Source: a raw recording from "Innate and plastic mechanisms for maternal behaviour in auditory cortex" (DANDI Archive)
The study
Isolated mouse pups emit ultrasonic distress calls, and virgin females can learn to retrieve them while co-housed with a mother and litter. The authors imaged excitatory or inhibitory neurons in the auditory cortex of female mice during tones, pup calls and time-morphed calls, to ask how much call sensitivity is innate and how experience and oxytocin shape it.

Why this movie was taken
It is one of many recordings made at baseline and during co-housing, to follow sound responses across stages. This C57BL/6 virgin was tested for retrieval every 12 hours; here she had just begun to retrieve. Prototypical calls (most common interval between syllables) were played; the session name lists calls 61f, p26 and js1, but sound times are not stored. One grey panel shows in vivo two-photon imaging of a calcium indicator (type not recorded) in inhibitory neurons; cells brighten as calcium rises with firing. Excerpt of raw frames 302-535 of 1220, about 0.26 s apart, 59 s; running mean of 3 frames (0.8 s), slight smoothing, fixed contrast. No motion or bleaching correction; scale not recorded; the picture may be rotated or mirrored. The clip was not chosen for its content and may be uneventful.

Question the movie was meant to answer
Does calcium change in inhibitory neurons while prototypical pup calls are played, in which cells, and when?

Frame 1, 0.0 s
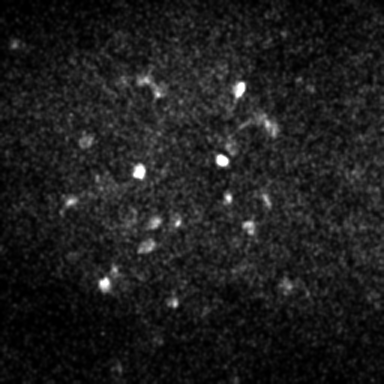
The inhibitory neurons of this female's auditory cortex release GABA onto excitatory cells and onto one another, and so help set when, and how strongly, cortex responds to sound. Thalamic and local excitatory inputs drive them; when they spike, calcium enters through voltage-gated channels and the indicator brightens, then fades over a second or so as calcium is pumped out. Prototypical pup calls test whether these cells are recruited, suppressed or indifferent just as she begins to retrieve. In other work, maternal experience and oxytocin shift the balance of inhibition and excitation evoked by calls.

Around twenty labelled structures are scattered through dark neuropil, as expected for a sparse inhibitory population with unlabelled excitatory cells between them. Four or five compact somata are very bright, while several others are faint; one next to a bright central soma looks like a pale ring, consistent with indicator kept out of the nucleus. A thin process, probably a dendrite, runs from an elongated bright structure nearby. The brightest cells may be firing tonically, but heavy expression or indicator filling the nucleus of an unhealthy cell would look the same. One frame gives only each cell's starting level; responses will have to appear as departures from it.

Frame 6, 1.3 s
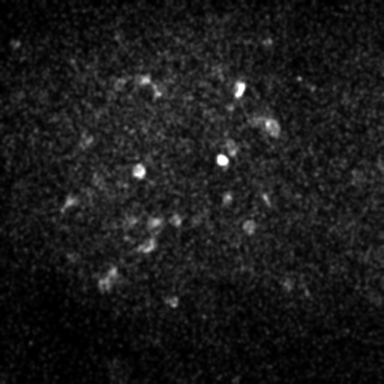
No inhibitory neuron shows a convincing calcium rise here, and the clearest changes are losses. The bright soma at the lower left edge of the group fades steadily over about a second until it is little brighter than the small body beside it. The small soma below the bright central cell also dims, mostly in the last half second. Decay after a burst of spikes, as calcium is pumped out, would have this pace.

However, the cells also change outline. The thin dendrite of the elongated cell disappears as its soma becomes rounder and ring-like, and two compact bodies lower in the group open into pale rings. Calcium does not reshape a soma, so the brain probably moved a few micrometres in depth, bringing different slices of the same cells into focus. Some or all of the dimming may come from that.

The bright central soma holds its level, but the faded lower-left cell no longer belongs among the steadily bright ones I described as possibly tonic.

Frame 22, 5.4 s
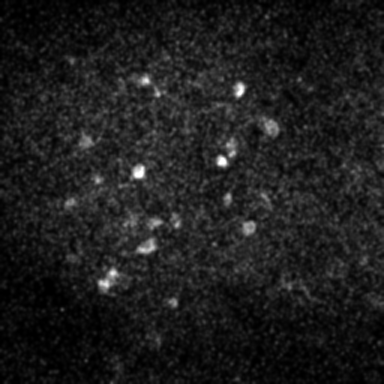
Several interneurons dip and recover together, which makes shared drive a real possibility alongside movement. The central soma falls to about half its level by 4.1 s and regains part of it by 5.4 s. The small soma below it and the right-hand soma of the faint row fall to about a third of their earlier levels and return on nearly the same schedule. In a baseline recording of the same field in this mouse, these three cells also rose and fell together while keeping their outlines, so they probably share excitatory input or a change of state.

Other cells join the recovery. The lower-left soma and the small body touching it stay dim until about 4 s, then brighten into two compact bodies; the soma left of centre gains more modestly, and neuropil in the lower part of the group rises by about a fifth. Calcium entry across a local network would fit. So would tissue returning to an earlier depth: the wedge-shaped cell fills out into an oval, the pale neighbour becomes clearer and thin processes appear at lower right, and calcium would not redraw outlines. Without sound times, I cannot call any of this a pup-call response.

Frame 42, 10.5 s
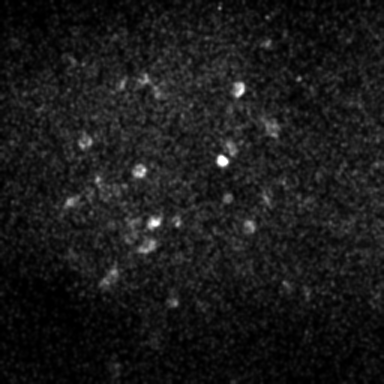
The middle soma of the faint row, just above the wedge-shaped cell, gives the strongest single-cell candidate for a calcium rise, in two peaks. It is faint to 6.9 s, about twice as bright at 7.7–8.2 s, dips by about a third near 9.0 s, then is bright again at 9.7–10.2 s. Its outline is the same in both peaks, so two bouts of spiking are likelier than a change of plane. Its right-hand neighbour rises with the first peak, near 8.2 s, and then declines.

Before this, the shared recovery crests. The central soma regains its early level by 6.1 s and then mostly holds; the small soma below it peaks at about 6.1 s, and the wedge-shaped cell is brightest at 5.9–6.4 s. The lower-left soma peaks near 5.6 s and loses over 40% of its signal by 7.2 s, a pace that suits calcium clearance after a burst, before its pair blurs into one streak. The soma left of centre later dims and opens into a ring, as expected if its nucleus excludes indicator. That reshaping shows that depth still varies, so it remains a rival for the cells that change outline.

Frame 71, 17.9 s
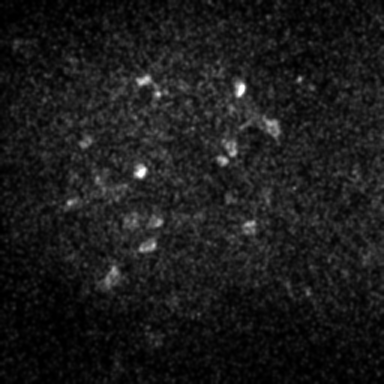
The coactive somata lose calcium signal together. The central soma declines from about 10.8 s to a low at 13.8–14.8 s, about a third of its starting level, while the small soma below it and the right-hand soma of the faint row fall by more than half. Reduced shared drive, perhaps through inhibition from other interneurons, could do this. The central soma then recovers a little near 16 s before dimming again.

The middle soma of the faint row ends its two-peaked activity less simply: it falls to 11.5 s, rebounds partly near 12.3 s, is dim by 13.1 s, then rises again briefly at about 17 s. Short bouts of spiking separated by calcium clearance would fit.

A change of depth probably explains part of the loss. As the central soma fades its pale neighbour gains a clearer outline, and the dendrite of the cell to their upper right reappears faintly near 15 s and at 17.9 s. The soma left of centre goes the other way: it brightens from about 13 s, eases near 16.6 s and is brightest at 17.9 s, with its pale centre filled in, so either calcium or a section missing the nucleus could be responsible. None of these changes can be tied to a call.

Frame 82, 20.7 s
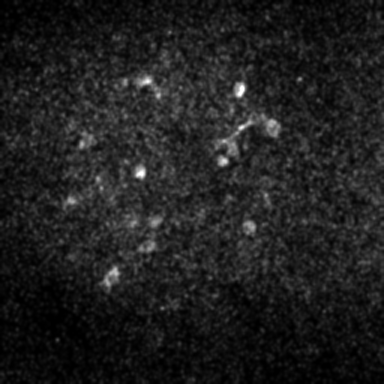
The dendrite seen beside the upper-right cell in the first second comes back into view, brighter than before. It stays faint until 19.7 s; by 20.2 s it extends toward and across the pale neighbour, and it is brighter at 20.7 s. A return of the plane that held it at the start is one explanation, since thin processes gain and lose focus easily. Local dendritic calcium entry or invading spikes is another: its probable parent soma brightens little and becomes more ring-like, but neuropil on the left side of the group begins to rise by about a fifth at 20.7 s, as shared input might produce. The pale neighbour loses its ring outline and the wedge-shaped cell fades, which favours at least some movement.

The soma left of centre stops rising: it dims from 17.9 s to a low near 20.0 s, then recovers slightly by 20.7 s. It stays compact as it dims, so calcium clearance is plausible. The central soma brightens from about 19 to 20.2 s, mostly as the dendrite strengthens, which makes it weak evidence for spiking.

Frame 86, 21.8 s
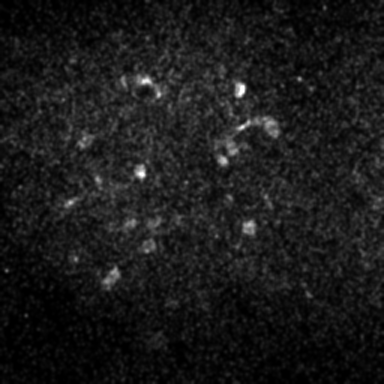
The left-sided neuropil brightens by about a quarter at 20.7–21.2 s and is back to its former level by 21.5 s. It stays up for just the span of the three-frame average and then drops, so the underlying event probably lasted about a quarter of a second. That is too brief for calcium clearance, and a quick movement of the tissue is likelier. The upper body of the lower-left pair peaks with it at 21.2 s and then dims.

The dendrite also peaks at 21.2 s, but it outlasts the haze. By 21.8 s a continuous arc joins it to the soma to the upper right of the central pair, its probable parent, while the far end over the pale neighbour has faded. Calcium clearing from the distal branch could contribute, but a shifted plane fits better, because the pale neighbour regains its shape at the same time. The elongated cell at upper left, a different cell, opens into a bright crescent around a dark centre, probably its nucleus.

The round soma at lower right brightens from about 21.2 to 21.8 s. A small calcium rise is possible, but its pale ring fills in too. The middle soma of the faint row dims, so the somata do not all rise together.

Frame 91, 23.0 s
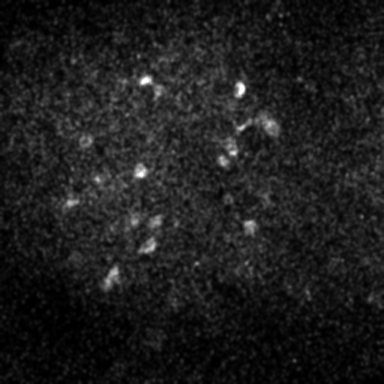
Several structures on the left side of the group brighten together from about 22.5 to 23.0 s. The wedge-shaped cell and the middle soma of the faint row above it stay dim to 22.3 s and then climb; the elongated cell at upper left, the upper body of the lower-left pair and the small body left of the soma left of centre gain as well, and the left-sided neuropil rises by about a fifth. Brief shared excitatory input to neighbouring interneurons and their fine processes could do this.

Movement remains a close rival. The wedge-shaped cell changes from a round outline back to its earlier wedge, and the elongated cell's crescent loses its thin arm and contracts to a compact bright body with a fainter patch beside it, too large a reshaping for calcium alone. A faint soma at far left and the small one below the central pair sharpen into rings, probably sections through indicator-free nuclei.

The round soma at lower right loses its small gain by about 22.3–22.5 s, which fits either calcium clearance or defocus. The dendrite remains visible. The central soma changes little, so the rise is regional rather than population-wide.

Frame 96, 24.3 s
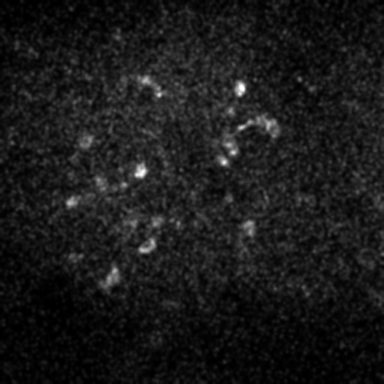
The regional brightening at 23.0 s does not last: the left-sided haze holds to 23.3 s and has gone by 24.3 s, and the elongated cell at upper left falls with it, mostly after 23.8 s. The small body left of the soma left of centre climbs until 23.6 s and then loses most of its gain by 24.1 s. That rise and fall over about a second and a half would suit a short burst of spikes or a brief shared input.

The tissue has probably also moved back toward the depth it occupied near 21.8 s, because features seen together then return together. The elongated cell becomes a thin arc joined to the patch beside it, the dendrite again runs continuously into its probable parent soma, and the wedge-shaped cell opens into a bright rim around a dark centre, probably its nucleus. Calcium clearance could dim the elongated cell, but would not redraw all three.

The wedge-shaped cell keeps its overall brightness as it changes shape, so its earlier rise remains ambiguous, while the middle soma of the faint row fades. The central and left-of-centre somata roughly hold their levels. Nothing here can be assigned to a call.

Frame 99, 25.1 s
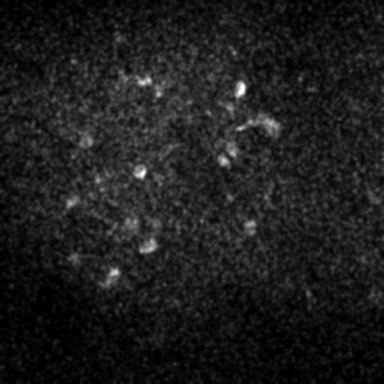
Another small shift in depth probably explains most of this interval, with no clear calcium rise in any interneuron. The soma left of centre opens step by step from a compact body into a ring with a darker centre, supporting the earlier reading that its nucleus excludes indicator. The wedge-shaped cell goes the opposite way: its dark centre fills in after 24.3 s. Opposite changes in two cells suit a plane leaving one nucleus and entering another. A thin process, probably a neurite, also emerges faintly between the soma left of centre and the central pair by 24.8–25.1 s.

The central soma loses its slight gain by 24.8 s, and calcium clearance could contribute, but its pale neighbour changes outline at the same time. The upper body of the lower-left pair looks brighter and more compact at 25.1 s, too late and too reshaped to count as spiking yet. The compact soma above the dendrite stays bright, so the losses are not general.

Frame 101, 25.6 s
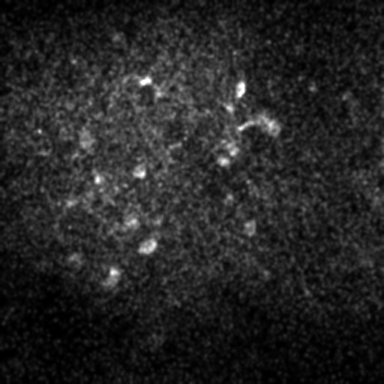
The neuropil and several somata brighten together, the nearest thing yet to a shared response in this network. From 25.1 to 25.6 s the diffuse haze rises steeply. Compared with 24.6 s it is up by about two-thirds in the upper left and half in the lower left, but by only a fifth or so on the right, so a uniform light leak is unlikely. The left soma of the faint row and the small body left of the soma left of centre both about double, and the wedge-shaped and elongated cells and the pale neighbour gain as well. Calcium entry into many fine dendrites and axons, and into some of the somata, under shared synaptic drive or a change in arousal could produce this. Smaller hazes near 21.0 and 23.2 s also favoured the left side.

The response is not universal: the middle soma of the faint row stays dim, and the soma left of centre dims as it loses its upper rim. The lower far-left soma also fades. The wedge-shaped cell fills into an oval, so a depth shift is still a rival and may add to the gains. Without sound times, this cannot be assigned to a call.

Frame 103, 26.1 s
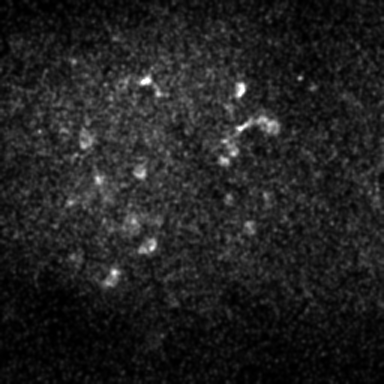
The shared brightening begins to fade, but its parts fade at different rates. The neuropil haze eases by 25.9 s and has lost about 40% of its gain by 26.1 s. The left soma of the faint row falls back and turns diffuse, and the wedge-shaped cell dims, while the small body left of the soma left of centre and the elongated cell at upper left stay close to their peaks. Calcium clearing faster from fine dendrites and axons than from a larger soma would give this order, though the three-frame averaging blurs the timing. A simple return of the focal plane should have taken these structures back together.

The dendrite goes on brightening and reaches farther toward the pale neighbour, so it lags the haze; later dendritic calcium or a continuing depth change could explain it. Movement is clearly present: the wedge-shaped cell reopens into a rim around a dark centre, the upper far-left soma becomes ring-like, and the thin neurite between the soma left of centre and the central pair fades. In the lower-left pair, the lower body becomes clearer as the upper dims slightly. The soma left of centre remains dim.

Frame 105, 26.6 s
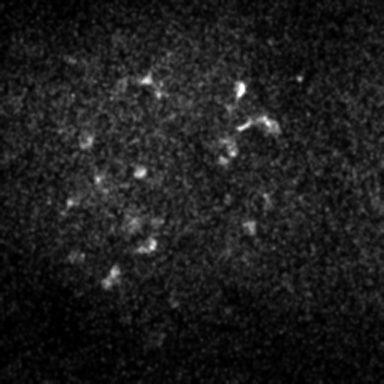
The neuropil has lost most of what was added around 25.6 s, while some cell bodies and the dendrite dim more slowly. Allowing for the averaging, the haze was up for only about a second and then fell within about half a second. That is quick for somatic calcium but possible for fine dendrites and axons, and also for a passing movement. The small body left of the soma left of centre keeps part of its gain, and the elongated cell holds its bright body to 26.4 s before it dims and turns triangular. The dendrite stays nearly as bright as at 26.1 s and joined to its probable parent, but no longer approaches the pale neighbour.

The soma left of centre fills from an open cup into a compact oval with only a slight gain in brightness. The upper far-left soma loses the upper part of its ring, and the wedge-shaped cell loses its dark-centred rim, as expected when the plane cuts nuclei differently. The upper body of the lower-left pair dims slightly while the lower holds. The central soma and the small one below it also dim. Shared drive with some movement therefore fits this episode better than either alone, but the two cannot be separated here.

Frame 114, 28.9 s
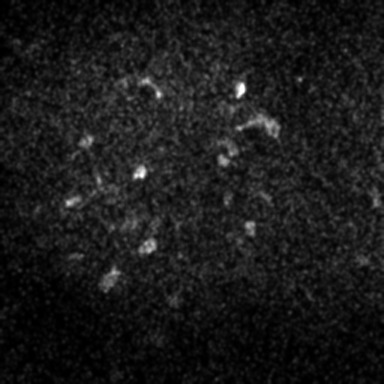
The central soma gives the most transient-like signal for some time. It is dim at 26.6 s, climbs through 27.1 and 27.4 s, is brightest around 27.6–28.2 s, then loses most of the gain by 28.7–28.9 s. A short burst of spikes, with calcium then pumped out, would fit this rise and fall in one compact cell. The neuropil brightens modestly at the same moment, about a fifth above its level at 28.9 s, and the elongated cell and the upper body of the lower-left pair gain a little too, so weak shared input is possible. The small soma below the central pair and the soma left of centre do not rise with it.

The pale neighbour loses its ring outline near the peak and regains an arc afterward, and a small process below the compact soma above the dendrite comes and goes at nearly the same time. A brief depth excursion therefore remains a serious rival.

Slower reshaping supports movement: the elongated cell is again an arc from 27.1 s, the lower-left pair merges into one oval body by 28.2 s, and the wedge-shaped cell closes into an oval. The lower far-left soma brightens late into a short bar, too reshaped to count as spiking.

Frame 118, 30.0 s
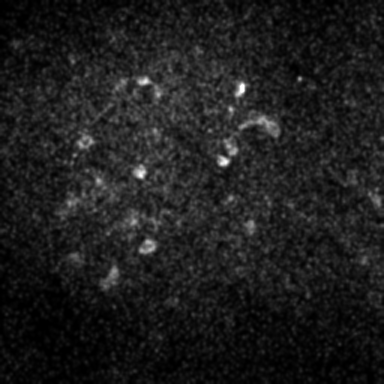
The central soma brightens again, together with another small rise in the neuropil. Having lost most of its earlier gain by 28.7 s, it starts up by 29.4 s and is clearly brighter and sharper at 29.7–30.0 s, while the left-sided haze rises by about a fifth over the same interval. The two also rose together at 27.6–28.2 s, so recurring shared input is possible. However, the pale neighbour contracts from an open arc into a small ring as this happens, so refocusing could explain part of the gain, and the second rise still cannot be called a calcium transient.

Depth movement is clear elsewhere. The upper far-left soma opens into a ring by 29.4 s, and the wedge-shaped cell does the same, probably as the plane enters indicator-poor nuclei. The bar formed by the lower far-left soma dissolves into haze, most steeply after 29.4 s, which confirms that its late brightening was not good evidence for spiking. A faint straight process, probably a neurite, emerges below the elongated cell as that cell's arc breaks apart. The lower-left pair narrows and dims, so the gains are not general.

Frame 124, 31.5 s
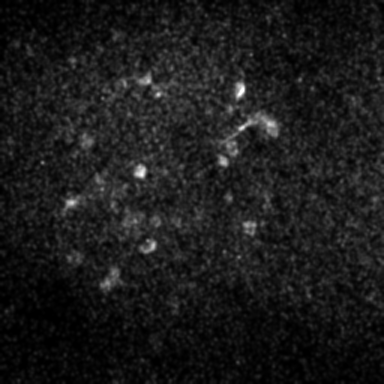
The lower far-left soma gives the strongest rise here: it is diffuse at 30.0 s, brightens into a compact body by 30.7 s, peaks around 31.0–31.2 s and eases by 31.5 s. A brief burst of spikes, with calcium then being cleared, would have this pace. However, a thin process, probably a neurite, appears beside it at 30.5 s before the soma peaks, and the soma itself changes from haze to a sharp body. The dendrite, its probable parent and the compact soma above it also step up within one frame at 30.7 s. Such an abrupt change in separate cells makes tissue moving into focus at least as likely, although shared input could also align them.

The central soma loses its second gain by 30.7 s and stays dimmer, as the dendrite extends across the top of its pale neighbour. When the dendrite appeared near 20.2–20.7 s the central soma brightened instead, so focus alone may not explain its dimming, and reduced firing remains possible.

Other outlines change too: the upper far-left soma loses its ring, and the neurite below the elongated cell vanishes. The soma left of centre stays bright throughout, and the central soma moves the other way, so no common response covers the group.

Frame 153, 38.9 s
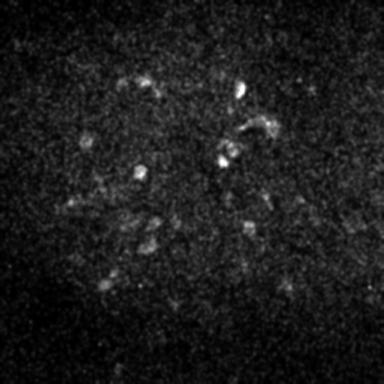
The upper far-left soma gives one of the cleanest calcium-like transients of the movie. It is a faint ring to 35.1 s, brightens sharply by 35.6 s, peaks at 35.8–36.1 s at nearly twice its former level and is almost back by 36.6–36.9 s. It is still a ring as it brightens, so a short burst of spikes fits better than a new plane. The soma left of centre peaks at nearly the same time, near 35.8 s, after an earlier peak at about 33 s; it later becomes a crescent and dims, so its fall may be partly focal.

The central soma regains brightness in stages. It reaches a low near 33.3 s, is brighter by 34.1–35.3 s, roughly holds to 37.6 s, and is brightest at 38.9 s. Repeated spiking could build calcium this way, whereas one short burst would have faded. At 38.9 s its pale neighbour also sharpens and the dendrite has returned after fading between 34.1 and 37.6 s, so the last step is probably partly focal.

Neuropil in the lower right rises by about 30% near 33 s, as the round soma there brightens, and rises again near 38.7 s. The lower far-left soma fades gradually, to about half its peak by 35.3 s, and a short neurite above the lower-right soma returns by 32.8 s and persists. None of these changes can be attributed to a call.

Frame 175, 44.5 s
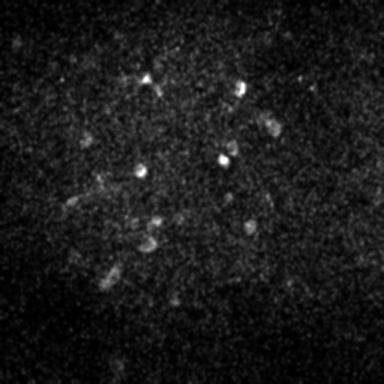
The central soma extends its staged rise into a plateau: it brightens by 39.9 s, is highest to about 42.0 s, and still keeps most of that level at 44.5 s. Repeated spiking that lets calcium in as fast as it is cleared would fit, since one burst should have faded. The small soma below it nearly doubles at 39.9–40.4 s, as the plateau begins, then fades by 42 s. In a baseline recording of this field the same two cells rose together for seconds at a time while keeping their outlines, so shared, sustained drive is a reasonable reading. The lower-right soma and the neuropil around it also brighten near 39.9 s, but only briefly.

Depth still changes. The pale neighbour loses its ring as the plateau builds and regains it at 43.5–44.5 s while the central soma remains bright, so the central soma does not simply trade places with it; a plane resting near the cell's centre could nevertheless help hold it bright. The dendrite shortens by 39.9 s and is lost by about 42.8 s, its probable parent shows a ring at 39.9–40.7 s and then blurs, and the lower-left pair merges into a streak. The soma left of centre alternates between filled and partly ringed. The onset is therefore shared by a few cells, but not the whole plateau.

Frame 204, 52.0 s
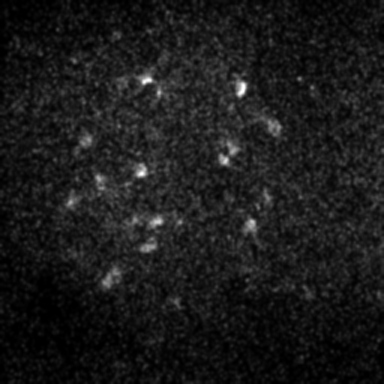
The central soma ends its plateau in two steps rather than a smooth taper. It is still high at 46.1 s, settles about a fifth lower from 47.1 to 49.7 s, then loses roughly 40% of what remains by 51.2 s and stays dim. Firing that first lessens and then stops would fit the steps, with the last fall near the pace of calcium clearance. The pale neighbour becomes brighter and more irregular until it almost touches the central soma at 52.0 s, while the small soma below the pair fades. Depth movement is a strong rival for the final change.

The upper far-left soma repeats its short transient: it brightens from 46.6 s, peaks near 47.1 s at well over its former level and is back by 47.9 s. The right-hand soma of the faint row is also clearest around 46.6–47.6 s. These may be brief bursts in a few cells, though the upper far-left soma fills in somewhat more than before.

The small body left of the soma left of centre brightens late, from about 50 to 52.0 s, and the middle soma of the faint row roughly doubles from a low at 50.7 s. Both are possible calcium rises, but the wedge-shaped cell has flattened into a bar, so new slices are in view. With no sound times, none can be attributed to a call.

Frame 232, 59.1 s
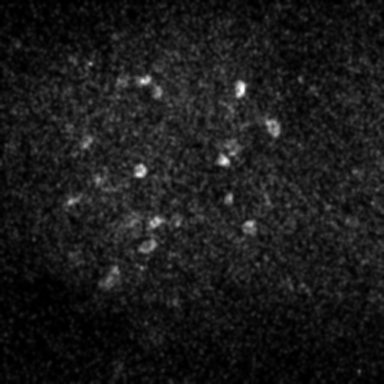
The middle soma of the faint row gives the clearest calcium candidate: it stays bright from about 52.2 to 54.5 s, dims by 55.8 s, then partly recovers at 56.8–58 s. Its outline matches that of its earlier bright episode near 8–10 s. Two to three seconds at high level is too long for one short burst, so sustained or repeated spiking fits better, followed by clearance.

The central soma and its pale neighbour trade brightness. The central soma nearly fades out by 55.6 s as its neighbour becomes a bright oval, then recovers by 57.3–57.9 s as the neighbour turns diffuse. Tissue moving through depth and back would do this and would also redraw their outlines; one interneuron inhibiting the other could produce opposite changes, but not the redrawing. The small soma below the pair returns with the central soma, as it has risen and fallen with it before, so shared drive may contribute. The upper far-left soma brightens near 57.3 s, and the soma left of centre opens into a ring at 59.1 s.

Across the clip, some rises occur in single cells and others in small groups, with neuropil on several occasions. Without motion correction and sound times, neither recruitment nor suppression by pup calls can be established.

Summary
Inhibitory interneurons of auditory cortex turn thalamic and local excitatory input into GABA release, which shapes how strongly and when neighbouring cells answer sound. Their spiking admits calcium, so brightening reports firing best when the same slice of cell stays in view. Here it often did not.

Rises came both in single cells and in small groups. The middle soma of the faint row brightened in two peaks at 7.7–8.2 and 9.7–10.2 s, and again from about 52.2 to 54.5 s, with the same outline each time. The upper far-left soma brightened for about a second near 35.8 and 47.1 s. The central soma was high to 2 s and from 6 to 11 s, rose briefly at 27.6–28.2 s and held a plateau from about 39.9 to 46 s. The small soma below it and the right-hand soma of the faint row followed its slow course. Near 25.6 s left-sided neuropil rose by half to two-thirds, while the left soma of the faint row and a small body about doubled and several other cells gained. Smaller hazes came near 21.0, 23.2, 28 and 30 s on the left, near 5.4 s in the lower part and near 33 s at lower right; that at 21.0 s was too brief for calcium.

Throughout, some somata switched between filled bodies and rings, and a dendrite visible at the start returned at about 20–33 s and near 38.9 s. Depth movement therefore probably explains many changes. In other work it matters most for very thin structures, while somata about 10 micrometres across change relatively little for shifts of a few micrometres (PMC7318612).

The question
The movie answers this only partly for calcium, and not at all for pup calls. Some interneurons probably changed calcium. The best candidates, because they brightened with little change of outline, are the middle soma of the faint row (7.7–10.2 s and 52.2–54.5 s) and the upper far-left soma (near 35.8 s). The central soma is a good candidate for slow changes: in a baseline recording of the same field it also rose and fell with the small soma and the right-hand row soma, there with outlines preserved. Near 25.6 s a regional rise in somata and neuropil is the nearest thing to a population response. None is fully secure: at 55.6–57.9 s the central soma and its pale neighbour traded brightness as tissue apparently moved through depth. Weak, sparse or suppressed responses are not excluded. Sound times, repeated presentations and motion-corrected traces would be needed to assign any change to a call.

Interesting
1. Neuropil, several somata and then the dendrite brightened around 25.6–26.1 s, and the haze faded before some of the cells. Shared input to a patch of interneurons, or arousal, could do this, with movement adding to it. Similar short hazes appear in recordings from this and another mouse. Confidence is moderate that the episode was regional, low for its cause. Simultaneous recording of a calcium-insensitive red marker, pupil size and sound would separate the causes.

2. The central soma, the small soma below it and the right-hand row soma rose and fell together here and before co-housing. They may form a coactive group with common excitatory input or electrical coupling, although a shared focal response could mimic part of this. Confidence is moderate. Fast volumetric imaging, with locomotion tracked, followed by paired recording would test it.

3. A dendrite, probably from the soma to the upper right of the central pair, reached toward and over the pale neighbour at 20.7 s. Contact between interneurons could allow inhibition or electrical coupling, but overlap in projection is equally likely. I am fairly sure of the process, and unsure of any contact. A z-stack, then paired recording or electron microscopy, would decide.

